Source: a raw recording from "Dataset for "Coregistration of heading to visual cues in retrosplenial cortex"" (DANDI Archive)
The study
The authors image calcium activity in posterior dysgranular retrosplenial cortex of awake, head-fixed mice in a round, air-floated chamber with visual cues on its wall, and ask how this cortex relates the sense of heading to visual landmarks. Heading is changed by a motor turning the chamber, by the mouse moving it, or by turning the mouse.

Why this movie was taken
It is one of many recordings, from the condition in which the mouse is slowly turned by its head plate inside a still chamber (first rotation block, lit according to the protocol). Male mouse SKKS116; excitatory neurons express GCaMP6s (Slc17a7-Cre transgenic), brighter when calcium rises. One grey fluorescence panel, two-photon, 1.63 µm per pixel (field about 780 µm). 150 frames, 0.4 s apart, 0 to 59.6 s, each averaging 4 raw frames. Heading stays at 359° until at least 4.5 s, reads 13° at 6 s, then increases by about 12° per second; one full turn is completed at 35.4 s. Frames are digitally turned back and shifted to hold cells in place, so edges and shading rotate, and focus can vary with angle. Fixed contrast, light smoothing, no bleaching correction. Cue positions were not recorded.

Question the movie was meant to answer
Does the activity of retrosplenial neurons vary with heading when the mouse itself is turned, and if so, how?

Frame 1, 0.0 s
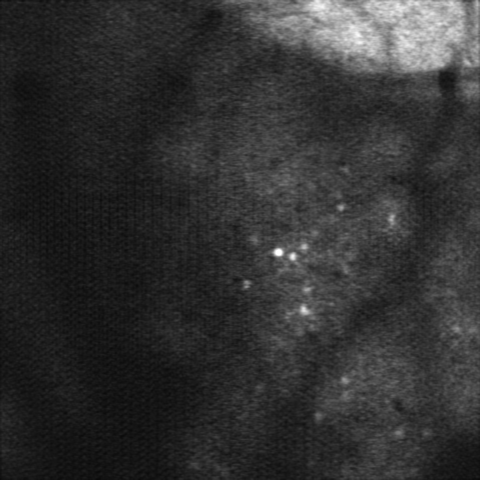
Excitatory neurons of the posterior dysgranular retrosplenial cortex are being read out through GCaMP6s, which brightens when action potentials let calcium into the cell and fades over a second or more, so it reports recent spiking rather than single spikes. From other work, retrosplenial cortex receives a strong head-direction drive from the anterodorsal thalamus [PMC10932540] and landmark information from visual cortex, and some of its neurons fire preferentially over a limited range of headings. Turning the mouse in a still, lit chamber moves the vestibular sense of rotation and the visual scene together, so any tuning found could draw on either.

The mouse is now stationary, facing 359°. Activity looks sparse: one soma is intensely bright beside a less bright neighbour, a few dimmer somata lie nearby, and most neurons do not stand out from the diffuse neuropil, the mesh of dendrites and axons. One frame cannot separate firing at this heading from high resting indicator or an unhealthy, calcium-loaded cell. The dark bands crossing the tissue are probably shadows of blood vessels above it. The intense, sharply edged patch at the margin shows no distinct somata and is crossed by fine vessels. It could be labelled neuropil lying outside the vessel shadows or non-neuronal tissue such as meninges, so its brightness cannot be assigned to neurons or used as a non-neuronal reference.

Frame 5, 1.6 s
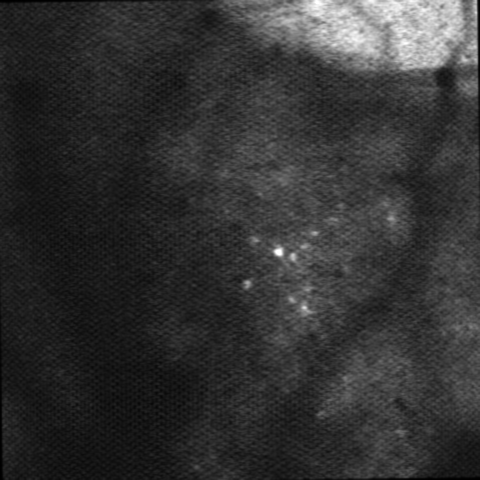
Individual retrosplenial neurons are changing their calcium levels while the heading still reads 359°, so the activity here is not fixed by heading alone. The less bright partner of the intense soma dims gradually, and a soma farther out toward the long vessel shadow fades over about a second, a pace that fits GCaMP6s decay after a burst of spikes. Meanwhile two small somata on the opposite side of the bright pair brighten modestly, and another appears near the cluster below it. The brightest cell stays near the display ceiling, which suits sustained firing or a persistently calcium-loaded cell but could hide small changes.

Ongoing input, arousal or small movements probably drive these fluctuations, giving a baseline against which turning-related responses must stand out. The mixed directions argue against a uniform brightness change, but slight tissue motion is an alternative: the frame edges tilt a little, and several somata across the vessel shadow dim together, as a small focus shift could produce.

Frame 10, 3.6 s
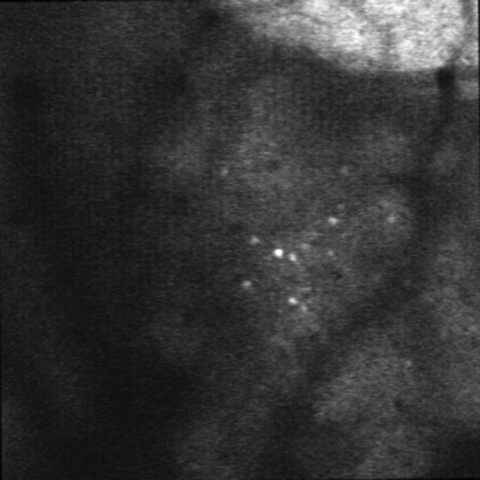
Different retrosplenial neurons are taking turns being active while the mouse still faces 359°, so this turnover cannot be a response to a changed heading. The partner of the intense soma, which had been dimming, brightens again at about 2.4 s and then fades over roughly a second. This fast rise and slower fall is what a fresh burst of spikes looks like through GCaMP6s. At the same time a soma farther out, toward the long vessel shadow, brightens and stays bright, which suggests continued firing, while the small soma between it and the bright pair fades.

In the cluster below, two somata about 25 µm apart swap rank, one rising as the other declines. Such unsynchronised changes favour separate spiking over a shared brightness change, although a small focus shift could still affect cells at different depths differently. Local input and arousal probably drive this activity. The brightest cell remains near ceiling and uninformative.

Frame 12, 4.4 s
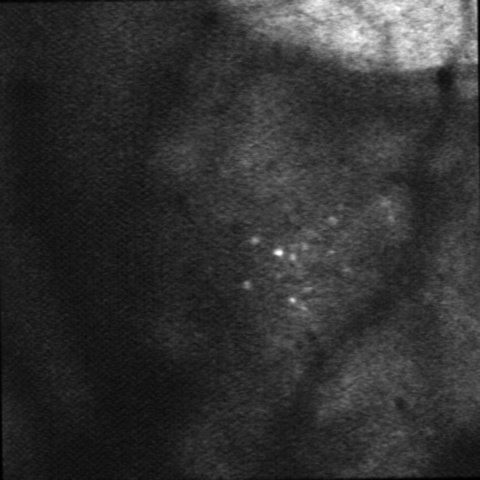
Several retrosplenial neurons are losing calcium together in the last moments before the heading reading changes, so this decline is part of the baseline and not a response to a new heading. The partner of the intense soma keeps fading. The bright soma farther out, toward the long vessel shadow, dims over about 0.8 s, a pace that fits GCaMP6s clearing after a burst, so any continued firing there was short-lived. Two faint somata, one far out on each side of the bright pair, drop into the neuropil by 4.4 s.

The decline is not universal. The small soma on the other side of the intense cell holds its level, and so does the recently risen soma of the cluster below, which fits separate firing. However, the somata look slightly smeared by 4.4 s, so a small movement or focus shift, perhaps at the start of turning, could explain part of the shared dimming.

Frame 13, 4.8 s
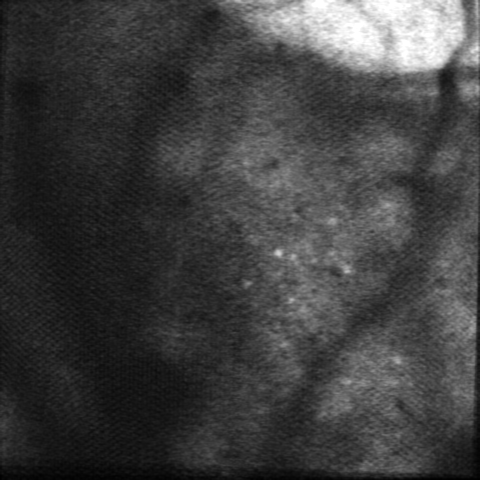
The brain has probably shifted relative to the imaging plane as the turn begins, so much of this change is unlikely to be neural. Within 0.4 s the intense soma, held at the display ceiling until now, loses at least a third of its brightness, and the small soma on its far side from the partner, steady until now, nearly vanishes. That is fast for GCaMP6s, whose half-decay averages about 0.4–0.65 s in Thy1-GCaMP6s mice [PMC4177405], and the vessel shadows sharpen at the same moment. A shallower plane would fit, though the direction is a guess.

The neuropil brightens by about a third and the bright marginal patch brightens with it, which could be focus or a surge of rotation- or arousal-driven activity. When the chamber was turned around this same mouse in another recording, the neuropil also jumped by about 30% within 0.4 s soon after onset, so turning the mouse is not required for such a step.

A soma toward the long vessel shadow stands out more, and small spots appear beyond that shadow. They could be neurons responding to rotation onset or arousal, but cells entering focus would look the same. This strengthens the case that the smearing at 4.4 s was early movement. Heading tuning cannot be judged from this step.

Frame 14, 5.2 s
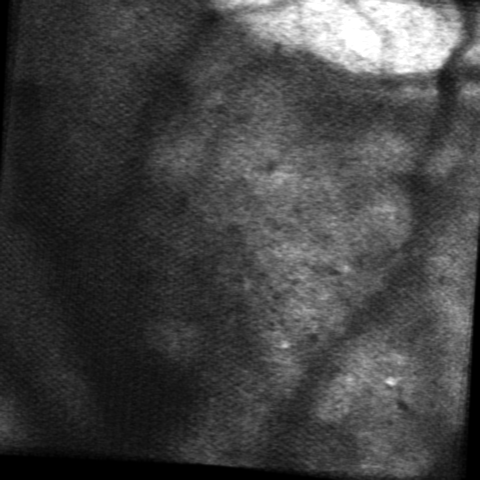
The plane has probably moved further through the cortex as the mouse starts to turn, replacing the sampled cells faster than their calcium could change. The intense soma and its partner are now lost in the neuropil, too abruptly for GCaMP6s decay alone, while the neuropil brightens further and is peppered with small dark gaps, probably unlabelled cell bodies, nuclei or capillaries. Fine vessels also sharpen across the bright marginal patch. The frame edges now tilt by a few degrees, confirming that rotation has begun.

Beyond the long vessel shadow, one soma becomes bright about 35 µm from the spot seen there at 4.8 s, which fades. A nearby dark gap stays put, so these are probably different cells. Another soma on the near side of the shadow brightens in place. Either could be firing at rotation onset, but cells coming into focus would look the same. Missing cells cannot be called silent at this heading.

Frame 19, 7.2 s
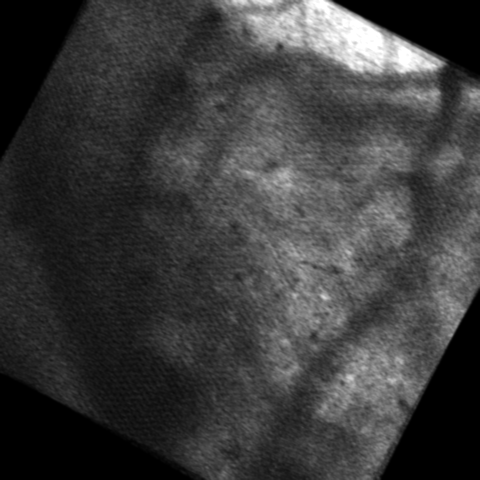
Several retrosplenial neurons are probably firing in short, separate bouts as the mouse turns steadily, reaching a heading of roughly 27°. Beyond the long vessel shadow, two more somata join the bright one at 5.6 s. One fades over the next two frames, another drops out by 6.0 s but returns at 6.8 s, and the original stays bright until 6.0 s and then weakens. On the near side, the soma seen earlier is lost by 6.4 s, while another peaks near 6.0 s, dims, and partly recovers by 7.2 s.

The dark gap beside the first group stays recognisable throughout, so the plane seems steadier here than during the jump at turn onset, and the staggered timing favours spiking. However, some losses within 0.4 s are fast for GCaMP6s, and a thin dark slit, probably a capillary, sharpens nearby, so small depth shifts still contribute. The intense pair remains out of view. These bouts could reflect rotation onset, arousal or heading; one pass cannot separate them.

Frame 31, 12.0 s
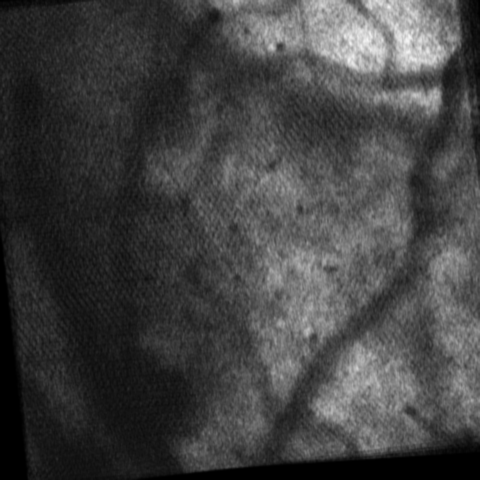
Two neighbouring neurons on the near side of the long vessel shadow are probably active in succession as the mouse turns from about 27° to 83°, a pattern that heading-tuned cells could produce. The first lies at the spot, about 45 µm from the dark gap, where a soma stood at 5.2–6.0 s, so it is probably the same cell in a second bout. It stands out from 8.0 s, peaks at 8.4 s and stays bright until 10.0 s (about 35–59°). Another about 30 µm away, barely visible at 9.6 s, becomes bright at 10.0 s, so the two briefly overlap. The second dips at 10.4 s and peaks again at 11.2 s (about 73°). In other work, retrosplenial head-direction cells prefer different headings, but one pass cannot separate heading from elapsed time or arousal.

The first soma disappears between 10.0 and 10.4 s, quickly for GCaMP6s and just as the second dips, so part of the handover may be a focus shift. By 12.0 s the second soma has nearly merged into the neuropil and those across the shadow are indistinct. That loss is probably partly optical too: the long vessel shadow and the vessels across the bright marginal patch sharpen together, suggesting a shallower plane at this angle. The lost somata cannot be called silent.

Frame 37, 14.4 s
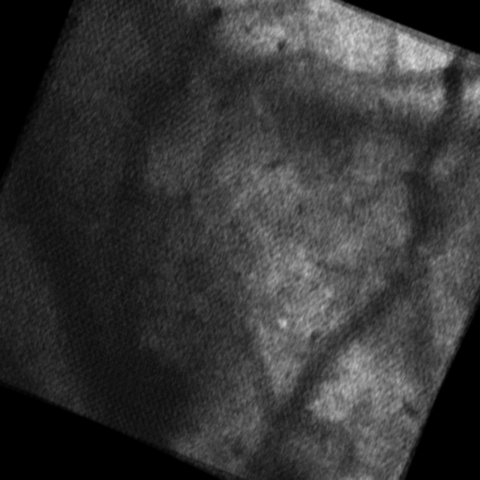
One retrosplenial neuron on the near side of the long vessel shadow is probably firing again, or still clearing calcium after firing, as the mouse turns from about 83° to 111°. Its soma, about 50 µm from the dark gap beside the shadow, nearly disappears by 12.4 s, climbs over 0.8 s to stand out at 13.2 s (about 96°), and is still bright at 14.4 s. Its position matches the soma that peaked at 10.0 and 11.2 s to within about 6 µm, less than a cell body, so it is probably that cell and not a new one. A fainter spot farther up the same side is clearest around 13.6–14.0 s, then blurs.

The dark gap keeps its contrast, which argues against a large focus jump, but the fine vessels over the bright marginal patch and the slit beyond the shadow are sharp near 12.4 s and soften from 13.2 s. The plane may have left the cell and returned to it. The neuron has therefore been visible over about 59–78° and again over 96–111°: one broad response interrupted by focus, or separate bouts. The later dimming of neuropil and patch could be optical or a shared fall in activity.

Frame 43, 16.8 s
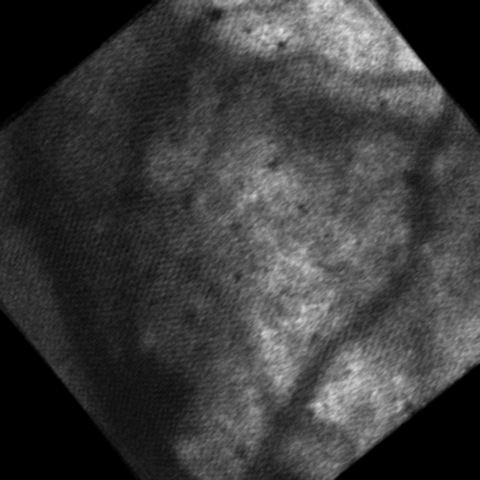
Much of this change probably comes from the sampled depth shifting as the mouse turns from about 111° to 140°, although some neurons may also be firing. The bright soma on the near side of the long vessel shadow fades from 14.4 to 15.2 s, a pace that GCaMP6s clearance or defocus could produce. At 16.0 s (about 130°) a soma reappears at that same spot, now one of about four in a row spanning roughly 130 µm. They weaken by 16.4 s and are nearly lost in the neuropil by 16.8 s.

Beyond the shadow, one soma peaks slightly later, at 16.4 s, then weakens. A joint burst could explain the shared onset and the lag could mean separate spiking, but the timing looks largely optical: the tissue blurs at 15.6–16.0 s, when the dark gap beside the shadow loses up to half its contrast, and by 16.8 s small dark gaps are crisp again. A brief shift toward the cell bodies would fit. The same soma has now stood out near 59–78°, 96–111° and 130°, so any tuning it has is not narrow, unless focus alone set when it was seen.

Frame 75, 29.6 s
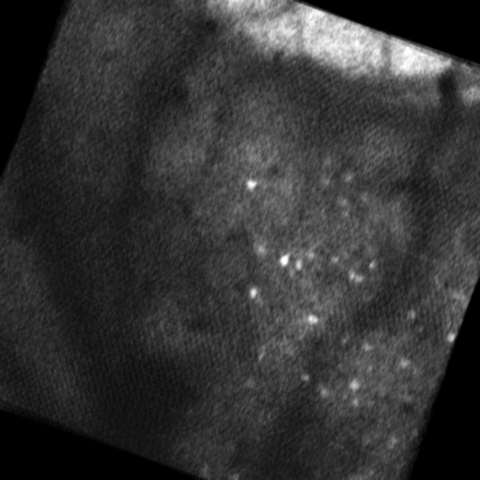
The plane has probably returned to near its original depth, bringing a population of retrosplenial neurons back into view at a heading of about 290°. From 22.4 to 24.0 s almost no somata stand out from the neuropil. Between 28.0 and 28.8 s many appear together on both sides of the long vessel shadow, most of them within 0.4 s, as the neuropil dims slightly, more likely a focus change than mass firing. An intense soma with a dimmer partner, probably the original pair, is among them, which supports an optical loss at turn onset. If so, its brightness here and at 359° suits broad or sustained firing, or a high resting signal, better than narrow tuning.

Beside the shadow, two spots are already bright by 25.2 s (about 238°). One persists to 29.6 s, perhaps a neuron staying active. The other keeps the same position relative to the dark gap as the soma seen at about 35–59°, so it may be that cell, visible again far from that heading. From 28.8 to 29.6 s, a soma beyond the intense one brightens while another across the shadow dims. Separate spiking could do this, but so could slight tilt, so tuning remains unresolved.

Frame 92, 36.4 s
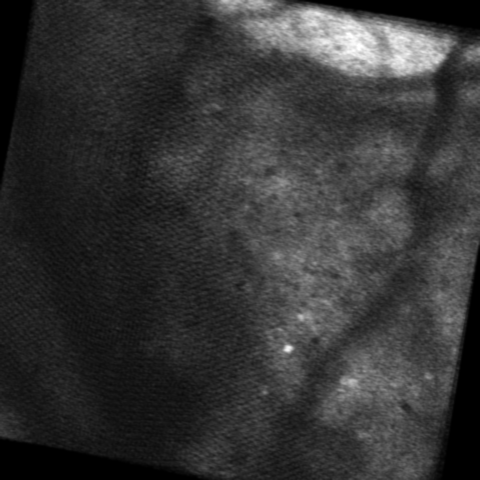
The sampled plane has probably moved away from the layer that held the original active pair, while a different retrosplenial neuron stays active for several seconds as the mouse turns from about 290° to 11°. Most somata visible at 29.6 s, the intense pair included, fade between 30.0 and 31.6 s. At 35.2 s (about 357°) at most a faint spot remains near the intense soma's position, although it was saturating at almost this heading when stationary. Turning itself therefore seems to change the sampled depth, so headings before and during rotation are not directly comparable.

A soma beside the dark gap, on the near side of the long vessel shadow, is weak at 29.6 s, stands out again by 30.4 s and persists to 36.4 s, dimming at 32.0 and 34.0 s. Its place relative to the gap is that of the soma seen at about 35–59° and again from 25.2 s, so it is probably one cell. A soma across the shadow dims at the same times, suggesting shared depth shifts or shared input. After 35.2 s they diverge: the first stays bright while the second and a small cluster near the first fade over 1.2 s, compatible with separate spiking and GCaMP6s clearance. Persistence across some 70° argues against very narrow tuning, but only a repeat turn can test heading.

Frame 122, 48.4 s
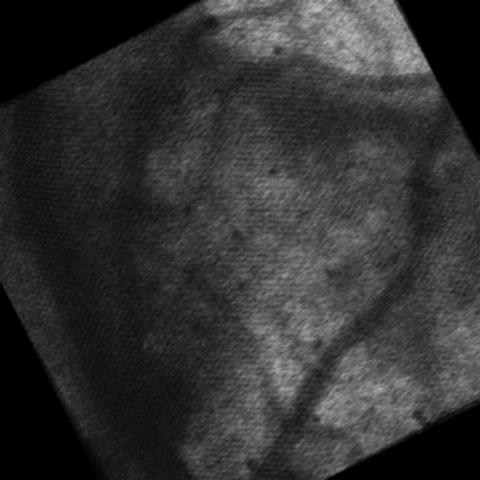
One neuron probably becomes active again on this second pass, at headings where it was seen on the first. At 42.4–43.6 s (about 80–95°) a soma stands out beside the dark gap at the spot of the first-turn soma seen at about 59–78° and 96–111°, at roughly half its earlier peak brightness, and it is gone by 44.0 s. This is what a broadly heading-tuned cell could do. However, the neuropil, vessels and dark gap look much as they did at these headings on the first turn, so a repeated depth could bring back the same cell without any heading signal.

Its neighbour, the soma that persisted to 36.4 s, stays bright to 38.0 s (about 28°) and fades into the neuropil by 39.2 s (about 43°). On the first turn it was bright to about 59°, so its visibility does not follow heading strictly; less firing or a small depth difference could explain that. No other soma stands out clearly to 48.4 s (about 152°), and the row seen near 130° does not return.

The neuropil is brighter and more uniform from about 41 s and the long vessel shadow sharper, probably a shallower plane among dendrites and axons, where most cell bodies would look silent. Around 44.0 s the slit beyond the shadow lengthens into what looks like a small vessel, supporting its reading as a capillary. From about 46.4 s the neuropil and the bright marginal patch dim together, from a focus change or a shared fall in signal.

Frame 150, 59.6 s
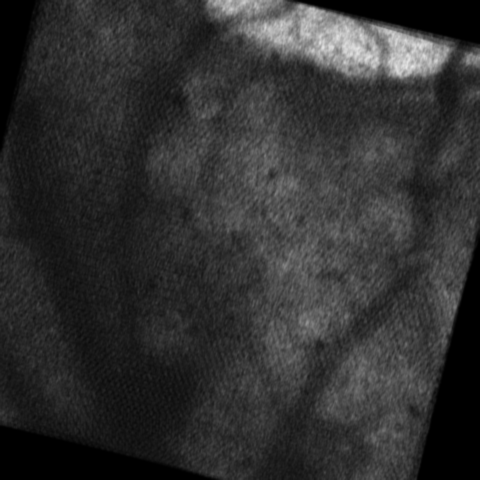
No individual retrosplenial neuron can be followed as the mouse turns from about 152° to 284°, because the cell-body layer seen on the first turn has probably stayed out of the imaging plane. At nearly this heading on the first turn, around 29.2 s, many somata stood out, including the probable intense pair; now only broad neuropil patches remain, some about 80 µm across and too large to be single cells. A small dark gap in the neuropil holds its place, so sideways misalignment is unlikely to explain the loss.

The neuropil dims while parts of the bright marginal patch brighten by some 15–20% and a vessel crossing it becomes clear from about 56.8 s. These opposite changes suggest shifting depth, tilt or the shading that turns with the field, rather than a loss of neuronal calcium.

Most of this stretch resembles the first turn at the same headings, which also showed few somata until about 276°. The abrupt return of the cell bodies there is not repeated, so sampled depth follows heading only in part. The absence of somata at the end neither confirms nor rejects tuning.

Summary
Retrosplenial excitatory neurons fire in sparse bouts, reported by GCaMP6s. From other work, some combine head-direction input from the anterior thalamus with visual landmark input.

From 0 to 4.4 s, with the mouse still at 359°, somata brightened and faded independently over about a second, probably from local input or arousal. At 4.8–5.2 s, as turning began, the intense soma and its partner were lost faster than calcium clearance would usually allow, so the imaging plane probably moved. During the first turn one soma beside a dark gap stood out at 5.2–6.0 and 8.0–10.0 s (about 35–59° in the longer bout), and a neighbour about 30 µm away at 10.0–11.6, 13.2–14.4 and 16.0 s (about 59–78°, 96–111° and 130°). At 28.4–30.0 s (about 276–295°) the original group reappeared with its spacing largely preserved, then faded by 31.6 s. The first soma, or one at the same place, was bright from 25.2 s, with gaps, and from 30.4 to 38.0 s (about 300–28°), with dips. On the second turn the neighbour reappeared, fainter, at 42.4–43.6 s (about 80–95°). From about 46 s no soma could be followed.

The kymograph shows tissue beside the bright patch brightening at about 5–18 s and again at about 37–47 s, at overlapping headings. Sampled depth therefore probably has a heading-linked part plus drift.

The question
This movie does not settle whether activity varies with heading. It shows heading-independent turnover at 0–4.4 s. One soma recurred on the second turn at 80–95°, inside the span where it was seen on the first, which a broadly tuned cell could produce. Its neighbour was bright to about 59° on the first turn but faded by about 43° on the second, and it was also visible over 300–28°, so its visibility did not strictly follow heading. Two passes are few, and because the tissue view largely repeated with heading, a repeated depth could imitate tuning. The group seen near 276–295° on the first turn was absent near 284° on the second, probably because the cell-body layer was out of focus, so that is not evidence against tuning. Many retrosplenial cells also follow turning speed, driven mainly by vestibular input [PMC8823706], which a nearly constant turn cannot separate from arousal. Deciding would need many turns with depth tracked, and turns in darkness or with moved cues to separate vestibular from visual drive.

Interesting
1. One soma is intensely bright at 0–4.4 s and again near 29 s. I am fairly confident it is the same cell, given its matching neighbours. In another recording of this mouse, with only the chamber turned, what is probably the same pair rises and falls independently, each at times the dimmer, so a permanently calcium-loaded cell is unlikely and prolonged firing is the better guess. A calcium-independent red marker, lower laser power to avoid the display ceiling, and repeat imaging over days would help.

2. A soma that was not distinct at 0 s is among the brightest at 29.6 s, although the original group is in view. It could be firing preferentially near 290°, firing spontaneously, or entering focus through slight tilt; my confidence in tuning is low. Volumetric imaging over repeated turns would test it.

3. The bright marginal patch contains small dark gaps about 10 µm across, like those in neuropil, and its brightness follows the neuropil from frame to frame, here and in that other recording. It could be labelled neuropil escaping a vessel's shadow, so it is not a safe non-neuronal control, although shared focus shifts would also link the two. A depth stack with vessel dye, followed by histology, would identify it.

